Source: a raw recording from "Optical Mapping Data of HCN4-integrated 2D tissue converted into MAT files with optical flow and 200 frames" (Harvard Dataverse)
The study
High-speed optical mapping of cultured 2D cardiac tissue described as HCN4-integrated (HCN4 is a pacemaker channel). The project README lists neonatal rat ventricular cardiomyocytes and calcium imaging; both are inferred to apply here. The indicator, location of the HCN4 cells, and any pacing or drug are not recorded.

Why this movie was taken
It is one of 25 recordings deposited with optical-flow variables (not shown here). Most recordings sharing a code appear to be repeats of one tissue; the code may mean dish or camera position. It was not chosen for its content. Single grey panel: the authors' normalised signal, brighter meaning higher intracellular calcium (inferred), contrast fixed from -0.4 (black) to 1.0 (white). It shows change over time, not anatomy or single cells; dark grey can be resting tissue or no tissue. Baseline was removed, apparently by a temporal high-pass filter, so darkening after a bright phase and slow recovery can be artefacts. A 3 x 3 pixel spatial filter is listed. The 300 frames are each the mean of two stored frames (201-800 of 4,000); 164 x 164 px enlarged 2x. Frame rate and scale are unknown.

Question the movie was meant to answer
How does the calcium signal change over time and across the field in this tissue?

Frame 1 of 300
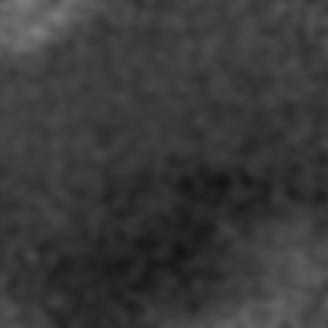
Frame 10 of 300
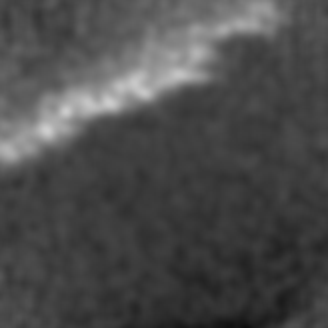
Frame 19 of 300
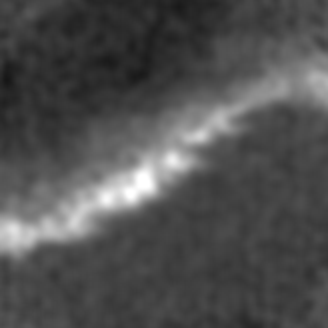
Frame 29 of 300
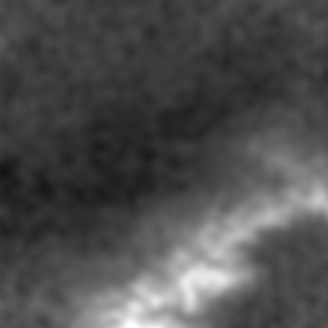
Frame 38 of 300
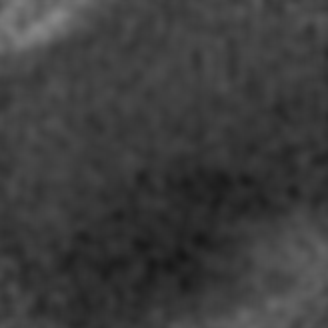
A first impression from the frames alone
Cycle lengthens by nearly 4%, but separation of source slowing from tissue slowing is weaker than the notes imply. The kymograph and notes give intervals rising from 37.0 to just over 38 frames. The notes contrast a half-frame change in crossing time with a six-frame lag, but that lag accumulates over seven cycles. The fair comparison is per beat: the cycle grew by about 1.2 to 1.5 frames, and a uniform 4% slowing of conduction would add only about 1.3 frames to a 33-frame crossing. A half-frame rise is still less than that, so source slowing is favoured, but some slowing of the sheet itself (cooling, dye or light effects, or a re-entrant loop passing through similar tissue) is not excluded. This matters because a focal pacemaker can slow with no conduction change, whereas re-entry slows when conduction around its path slows.

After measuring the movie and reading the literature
Beat slows 3–4%; crossing slows 2–3%, then stops
In one sheet of beating heart cells, the time between waves grew by 3–4% over eight beats while each wave took 2–3% longer to cross the view, nearly all in the first four beats, so the tissue itself slowed as well and the cause of the longer beat, which lies out of view, is not settled.

A heart-cell sheet can slow because its trigger slows or because its tissue conducts more slowly. A focal pacemaker can do the first alone; a re-entrant loop slows when conduction along its path slows. The tests that would decide here (full recording, temperature log, HCN block, a view of the source) cannot be run, so what follows is about timing, not cause.

The reader's numbers hold. At 1,616 sites the intervals run 36.99, 37.33, 37.66, 38.03, 37.93, 38.47 and 38.22 frames: +3.3%, +4.0% at peak. Crossing also lengthens: by 0.5 frame (+2.0%) over most of the field, or 0.9 frame (+3.0%) between the extreme sites. Map-wide stretch is +2.11% (CI 1.84-2.44) from beat 1 to 8, and +1.33% without beat 1. All 9 subregions stretch. The tissue really slowed.

The refuter, crossing growing in proportion to the cycle, is partly met. Over the first four beats, crossing (+2.0 to 2.8%) and interval (+2.8%) are similar. After that, crossing moves 0.1% while the intervals lengthen about 1%. So "source slowing favoured" is weaker than stated at first and stronger later. If re-entrant, the field would supply 40-73% of the added cycle, depending on how crossing is defined.

Processing is unlikely to explain it. Pair-averaging affects all beats alike, a synthetic null is flat and proportional slowing looks different, amplitude-free timing agrees, and 4 of 5 file joins show no step, the fifth having no data. Excerpting does matter: the start of the rhythm is unseen, and beat 1 lies at the edge.

The joint rise appears in 0 of 3 other movies, probably of the same tissue. In 1218 the cycle rises 0.9% while crossing falls 0.3%; in 1222 crossing rises 0.3% with no net cycle change. These two share a cycle length within 1% yet cross in 24.4 and 21.4 frames, so crossing does not set the period of that slower rhythm in any simple way; it may not be 1226's source. In 1230 the left keeps about 36 frames while the right is captured from about 43, which fits a faster off-field source, focal or re-entrant.

Committed reading: tissue slowing that settles plus extra lengthening outside the imaged path (0.75 that such extra exists; 0.55 focal). Unchanged transient width does not support cooling but cannot exclude it. 

The record reports none of this and has no paper. The nearest paper opened, PMC4452796, shows period instability and both source types in such cultures; only the per-beat split is new, from one movie of one tissue.

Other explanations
(1) Re-entry with the field in its path, about 0.3. For: 0.5-0.9 of the 1.24 added frames is in the field; the gap from exit to next entry is only about 6 frames, so a loop would lie almost wholly in view; early slowing looks proportional. Against: late beats lengthen without crossing change, the gap grows about 10% (5.99 to 6.61), and no return path is seen. 
(2) Common slowing of source and tissue by cooling, light or dye, about 0.2. For: both lengthen early and amplitude falls 4%. Against: late saturation of crossing only, constant transient width, opposite small crossing drifts in 1218 and 1222. Different sensitivities could reconcile it. 
(3) Fixed-rate pacing of 1226, under 0.05: intervals drift 1.5 frames against about 0.01 error. 
(4) Processing artefact, under 0.05: averaging in pairs blurs all beats alike; no step at 4 of 5 joins; null simulation is flat. Beat 1 is near frame 1, but beats 2-8 alone still give +1.33%. 
(5) HCN-specific slowing: not testable.

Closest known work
Nearest opened: PMC4452796 (passages): neonatal rat monolayers imaged for calcium, with spontaneous focal and re-entrant activity and period variability. Same: kind of tissue and signal, period instability, both source types. Differs: no per-beat split of cycle from crossing time; its re-entry is visible and highly stable (255 ms). 
PMC5644204 (passages): progenitor cells on rat monolayers cause conduction slowing and faster spontaneous rhythms by separate mechanisms. Same: rate and conduction separable. Differs: steady-state comparison on electrode arrays. 
PMC5877903 (passages): simulated pacemaker cells in monolayers; no drift, no re-entry detected. 
PMC13450847 (passages): monolayer coupled to a simulated loop; alternans rather than drift. 
PMC11802512: opening of abstract only; cycle length and excitable gap used to infer atrial fibrillation mechanism. 
Left as new: only the beat-by-beat numbers for this recording.

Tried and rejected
Beat-1 edge effect: dropping beat 1 leaves +1.33%, though it does remove over a third of the stretch. Threshold bias: template timing agrees. Noise: null simulation flat. Splices: no step at 4 of 5 joins; the fifth is untestable. Slower transients as a sign of cooling: none. Ordinary restitution: a longer cycle should speed conduction; 1226 (38 frames) is about 6% slower than 1218 (59) but about 20% slower than 1222 (58), so conduction does not follow rate alone. Early 1230 beats as conduction slowing: wave pattern changing. Full 4,000-frame trend, temperature, ivabradine: cannot be run. My first figure of a 40% field share: kept only as the lower bound, since extreme sites give up to 73%.

